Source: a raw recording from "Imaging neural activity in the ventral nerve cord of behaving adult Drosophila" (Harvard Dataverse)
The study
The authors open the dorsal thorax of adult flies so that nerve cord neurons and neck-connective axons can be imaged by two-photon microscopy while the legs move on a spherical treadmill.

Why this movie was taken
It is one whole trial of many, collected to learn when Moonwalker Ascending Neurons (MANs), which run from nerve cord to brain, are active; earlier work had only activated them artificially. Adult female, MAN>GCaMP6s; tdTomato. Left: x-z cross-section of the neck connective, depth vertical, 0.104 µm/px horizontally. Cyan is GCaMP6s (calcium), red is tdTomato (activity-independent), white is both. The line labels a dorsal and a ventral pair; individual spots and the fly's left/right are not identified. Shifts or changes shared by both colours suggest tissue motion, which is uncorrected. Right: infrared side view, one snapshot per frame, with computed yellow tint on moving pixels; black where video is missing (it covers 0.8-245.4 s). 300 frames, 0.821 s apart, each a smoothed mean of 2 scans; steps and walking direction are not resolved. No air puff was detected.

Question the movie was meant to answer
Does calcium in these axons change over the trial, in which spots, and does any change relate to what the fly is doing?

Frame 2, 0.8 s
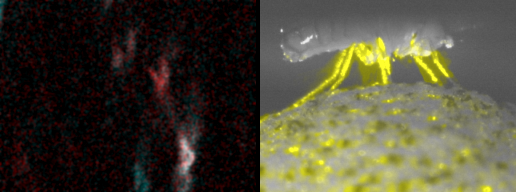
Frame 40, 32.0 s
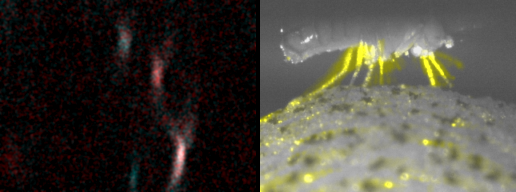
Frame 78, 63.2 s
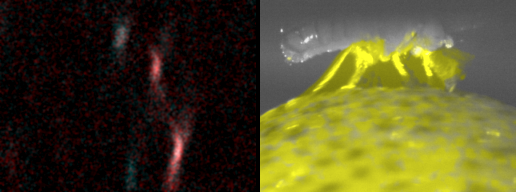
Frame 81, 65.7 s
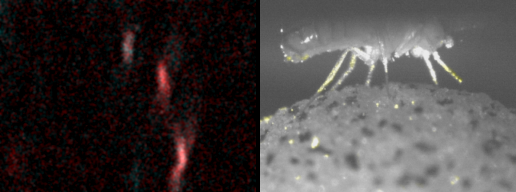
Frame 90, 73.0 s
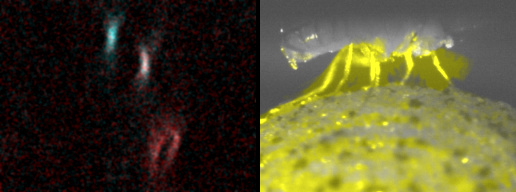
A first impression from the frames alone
The paired axons burst at variable delays inside walking bouts, usually with an abdomen movement and tissue shift. Seen: GCaMP6s jumps against fairly steady tdTomato in both axons together, about 1 to 7 s after walking starts. By the notes' count, the abdomen tip moved at or within one frame before 20 of 23 rapid rises, against about a third expected for random walking moments. Vigorous walking without a rise occurs (e.g. 63.2, 121.5-125.6, 151-155, 229.8-232.3 s). An abdomen movement without walking (146-147 s) brought no rise. Inference: the axons report a specific whole-body action within walking, such as pushing on the ball, reversing or bracing, rather than walking or vigour. That is a more natural trigger than those in activation studies. Walking direction and lead or lag are not resolved.

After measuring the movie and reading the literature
Moonwalker axons burst during brief whole-body actions
In this fly two axons from nerve cord to brain burst not simply whenever it walks but at brief moments within walking when the abdomen moves (18 of 19 bursts), which probably marks the ball-pushing action that the authors already reported for these neurons, although pushing itself could not be tested in this film.

What could not be tested comes first: whether the fly pushes or reverses at a burst. The film does not resolve steps or walking direction, and ball height failed as a substitute. The push therefore comes from the literature, and I rate the interpretation as partly supported.

The observation itself stands in this fly. The upper patch and middle profile rise together (r=0.94) in 19 bursts, all in or next to walking and 0 to 7.4 s after a bout began. GCaMP rises 2.6-fold while tdTomato is nearly flat. Abdomen movement lies within one frame of 18 of 19 bursts, against 42% when bursts are shifted within walking (p=0.005). The GCaMP/tdTomato ratio gives the same count. Of the abdomen events during walking, 18 of 23 have a burst nearby, against a base rate of 41%. Ball motion does not predict bursts (r=0.00), and legs hardly do (0.13).

Some results go against a tight link. Frame 191 begins a burst without abdomen movement. The abdomen moved clearly at 229.8-232.3 s with no burst, which the reader had listed only as vigorous walking. Foreleg action with abdomen movement also brought none. tdTomato is weakly related to the abdomen (r=0.16), so a little shared motion remains.

The other three flies only partly agree. Coupled bursts repeat in 3 of 3. The onset test on abdomen tint fails in 3 of 3 with raw GCaMP and passes in 1 of 3 (10/13, p=0.012) with the ratio. Image difference at the abdomen relates to drive in 3 of 3, but in fly 4 the result changes sign with the choice of box, and tint there is negatively related. Dim abdomens limit two films. The abdomen is thus a strong sign of bursts in one fly, not shown as a general rule.

The source paper reports the core result: dorsal MAN events accompany rapid back-and-forth ball rotations, seen in video as six-legged pushes on the ball (748 and 746 events, 5 flies). It says that lead or lag cannot be decided. A later survey finds MANs encoding pushing and backward walking more than forward walking. Head and abdomen were glued to the stage, so a push could shake both abdomen and cord; this mechanism is my inference.

What is left as new is small: abdomen movement and a tissue jolt at bursts, robust in one fly. Averaging two scans could blur timing and double the axons, but not create a green-only rise. Full-rate abdomen, leg and ball tracking could decide whether body load matters beyond the push.

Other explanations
1. Motion artefact. Test: same analysis on tdTomato. Fly 2: GCaMP 2.59x against tdTomato 1.03x; ratio keeps 18/19; but tdTomato has a weak link to abdomen (r=0.16) and 19/34 onsets. As full cause of fly 2 bursts about 3%; it does contaminate raw onsets in fly 1 (tdTomato 1.44x).
2. General walking or vigour. Fly 2: ball drive r=0.00; bout-start drive 0.21 against 0.83 at abdomen events. The tint saturates, so speed is poorly measured. About 5%.
3. Backward walking or reversal without a push. Untestable here; Chen et al. 2023 report both pushing and backward walking for MANs. About 12%.
4. Direct abdominal motor or sensory signal. Against: abdomen movement without bursts and inconsistent repetition. About 5%.

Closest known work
PMC6197219 (opened; source and nearest): same line and dataset, same conclusion that the bursts mark a specific whole-body action, the pushdown, with ball velocities that this movie lacks. Left as new: only the abdomen movement and tissue jolt at bursts, and the shift test within walking, robust in one fly.
PMC10076225 (opened by keyword): MANs show 'a more prominent expected encoding of pushing and backward walking as well as weaker encoding of forward walking', with pushing often co-occurring with forward walking. It tracks abdomen pose, but the passages returned do not link MANs to the abdomen.
PMC7710706 (search result only, not opened): backward walking circuits of descending neurons.

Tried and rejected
Ball-edge height as a measure of pushing: edge jumps with speckle (SD 6.7-16 px); the null is not evidence.
Abdomen tint in fly 4: picks up hind-leg grooming.
Raw GCaMP onsets in fly 1: tdTomato rises 1.44x, so the ratio was added.
Low-tdTomato frames were interpolated (5 in fly 3, 9 in fly 4).
A script failed on syntax, rerun as a check.
Display processing: each frame is a mean of 2 scans, smoothed, contrast clipped and gamma 0.75. Averaging doubles profiles during jolts and blurs lead or lag, and uncorrected motion can alter both colours, but neither could give a 2.3-2.6x rise in GCaMP with tdTomato flat. The x-z section does not exclude some motion effect: see tdTomato r=0.16. One snapshot per behaviour frame can hide pushes; the yellow tint sums 30 fps motion and saturates on the ball.
Many signals, thresholds and flies were tested without multiple-test correction; circular-shift p-values cannot fall below 0.004-0.007.

